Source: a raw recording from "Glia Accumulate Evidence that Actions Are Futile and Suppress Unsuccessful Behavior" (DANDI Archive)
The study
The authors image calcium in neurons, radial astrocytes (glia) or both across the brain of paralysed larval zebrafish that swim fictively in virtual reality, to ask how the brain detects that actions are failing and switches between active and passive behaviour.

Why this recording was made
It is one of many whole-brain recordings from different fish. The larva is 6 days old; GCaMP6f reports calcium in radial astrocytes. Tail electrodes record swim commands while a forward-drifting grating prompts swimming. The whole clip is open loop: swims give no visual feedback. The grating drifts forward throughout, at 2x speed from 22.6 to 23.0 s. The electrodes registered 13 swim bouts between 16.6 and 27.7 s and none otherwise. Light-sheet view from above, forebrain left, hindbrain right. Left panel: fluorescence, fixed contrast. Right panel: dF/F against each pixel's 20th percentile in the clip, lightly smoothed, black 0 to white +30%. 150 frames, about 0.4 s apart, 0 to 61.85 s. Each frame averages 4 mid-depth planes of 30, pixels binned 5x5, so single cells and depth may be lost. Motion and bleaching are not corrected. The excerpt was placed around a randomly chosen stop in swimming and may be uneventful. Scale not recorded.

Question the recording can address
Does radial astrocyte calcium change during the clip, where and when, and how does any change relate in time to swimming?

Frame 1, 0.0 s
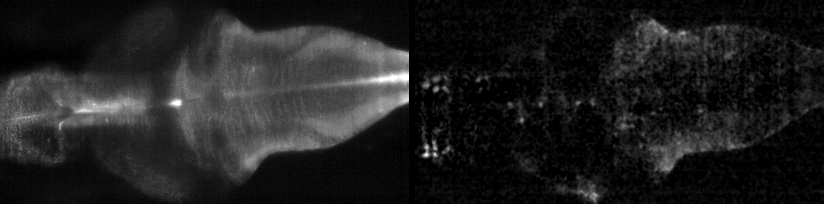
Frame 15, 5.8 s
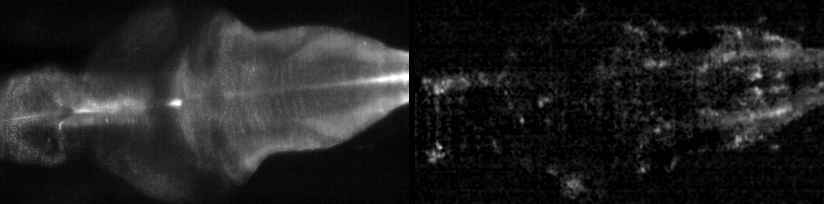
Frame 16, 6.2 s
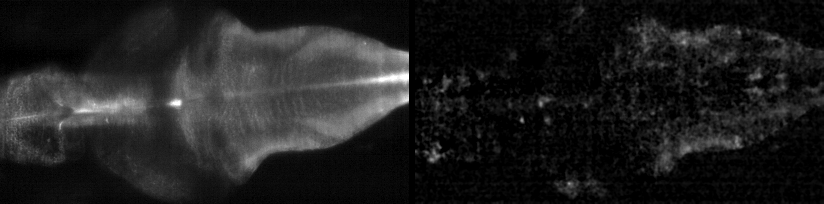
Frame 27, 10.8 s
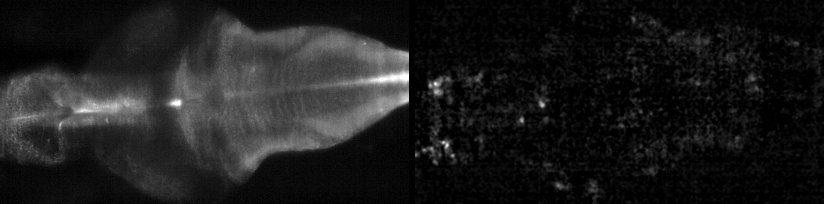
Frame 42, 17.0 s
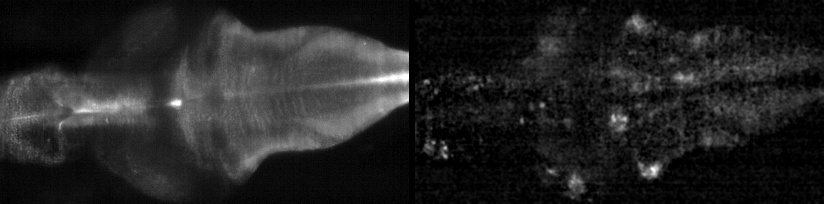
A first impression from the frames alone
The periodic lateral midbrain signal seems to travel instead of blinking in place. The notes treat this as one patch that relights about every 3.8 s. Across the contact sheets its position also depends on phase. Each cycle starts caudolaterally (0.0, 12.0, 15.8, 19.9, 38.6 s), is brightest midway (5.0, 8.7, 24.1, 43.2, 51.1 s) and ends rostromedially (7.1, 10.4, 14.1 s). Around the turnover two spots coexist as the next cycle begins caudolaterally (3.3, 18.3, 22.8, 29.9, 52.7 s). A spot that sweeps and restarts is what a tail-to-head moving bar would produce across a retinotopic tectum. This would be visually driven calcium in astrocyte processes, or neuropil signal leaking into the channel. A moving illumination pattern from the stimulus display or the microscope could look the same. Positions were judged by eye from sampled frames.

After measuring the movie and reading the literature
Tectal glia-line calcium wave follows the moving grating
In four of four fish carrying a calcium sensor meant for glia, brightness sweeps from back to front across one side of the visual midbrain in time with moving stripes, and in the three fish where the stripes briefly sped up the sweep jumped ahead by about the expected amount, but whether glia or stray neuronal label carries it could not be tested.

First, what could not be tested or went against the claim. These binned, plane-averaged, single-colour images cannot say whether glia or neurons carry the signal. Grating phase is not logged, the drift is never reversed, and single planes are unavailable, so a retinal map is inferred. The upper tectum failed twice: its direction varies between fish, and its phase advance in this movie did not beat placebo times.

The larva watches stripes drifting from tail to head. If tissue maps visual space, activity should sweep from its caudal end forwards and restart with each stripe. The lower lateral midbrain does this. The patch slides rostrally while another appears behind it, in 16 of 16 cycles. The lower side of all three other glial fish does the same in every cycle or block counted; two neuronal fish show shallower gradients. Off-frequency counts on the same pixels are also one-sided, probably by leakage, so the counts show consistency only.

The stronger test is the brief doubling of grating speed. A driven rhythm must stay about 0.4 s ahead. Here the advance was 0.41 s and the best-fitting time was 23.03 s. Across three glial fish, 4 of 4 pulses on the lower side exceeded every placebo time, with advances of 0.33-0.63 s. In one neuronal fish lock weakened when swims moved the grating.

Stray light is unlikely: hindbrain is near noise and empty pixels do not show travel. Motion is below 0.002 px. Sampling cannot explain it: three frame rates give the same frequency and aliases predict the wrong advance. Plane averaging could bend the path but not create rhythm or advance. The excerpt was centred on a swim stop, to which the wave shows no clear relation.

On cell type the evidence leans away from glia. Fractional modulation is larger in glial fish, but absolute amplitudes overlap those of neuronal fish. Lags of 0.2-1.3 s are shorter than the 2-3 s reported for Xenopus tectal radial astrocytes, although those cells are said to be driven by retinal axons, which would allow mapped glial responses.

The nearest opened work is that review of ferret and Xenopus astrocytes. What remains new is a stripe-by-stripe sweep in a zebrafish glial line. The record does not mention it; the source paper could not be opened. So this is a confirmed stimulus-driven wave, a likely map, and an open question about its cells.

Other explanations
(a) Stimulus light or moving illumination: under 2%; hindbrain near noise, empty pixels tiny and not travelling. (b) Intrinsic oscillator: under 1% for the lower side; 0 placebo times match the advance at any of 4 pulses, and the frequency doubles between sessions. (c) Motion: under 1%; <=0.0017 px at this frequency. (d) Sampling alias of a faster rhythm such as heartbeat: under 2%; three sampling rates (2.41, 2.47, 2.60 Hz) give the same 0.257 Hz, and aliases predict a step of 0.067 or 0.139 cycle against 0.105 +- 0.009 measured. (e) Plane averaging: a plane mean could add patches from different depths with different phases and so distort the path; it cannot create the rhythm or the advance, but single planes were not available to exclude it as part of the apparent sweep, about 10%. (f) Eye movement: unlikely, fish paralysed. (g) Patch blinking in place: contradicted on the lower side. (h) Local ON/OFF or motion-tuned patches giving phase differences without a map: about 15%, best fit to the disordered upper side. (i) Neuronal or axonal label in the glial line: about 60%. (j) Fast radial astrocyte processes: about 30%.

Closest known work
Nearest: PMC10520262 (opened; review): ferret visual-cortex astrocytes have receptive fields and tuning; Xenopus tectal radial astrocytes respond to looms 2-3 s after neurons, apparently driven by retinal-axon glutamate. Same: visually evoked, feature- or place-selective glial calcium, in one case in tectum. Left as new: zebrafish glial line, drifting grating, cycle-by-cycle sweep with mostly sub-second step latency, if it is glial at all. PMC4632942 (opened): mouse visual-cortex astrocyte microdomains under drifting gratings; no change in event frequency, no orientation tuning, no wave. PMC12889612 (opened): similar virtual reality; tectal neuropil neurons encode visual motion; passages read show no glial response to grating phase. PMC12265949 (opened): futility assay; passages read contain no tectal glial visual signal. PMC12284069 (opened): zebrafish habenular astroglia tested with light and vibration, not tectum. PMC8777272 and PMC3685220 (not opened, search openings only): neuronal tectal motion responses.

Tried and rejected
Iterative phase tracking of the upper tectum slipped a cycle at about 38 s; replaced by left-out templates. Upper-tectum direction: plane fit and local gradients disagree; and it varies between fish (10/15, 15/15, 6/15); claim dropped. Upper-side phase advance in the main fish: failed the local placebo test; claim dropped. dF/F as evidence for glia: weakened by overlapping absolute amplitudes. Off-frequency cycle counts are not a clean null because short windows leak. Latency is not uniform: 1.3 s in fish 20161206-2, so the pooled 0.3 s is not used. Swim-state gain: tested, no clear effect. A faint 1.02 Hz line was not pursued.

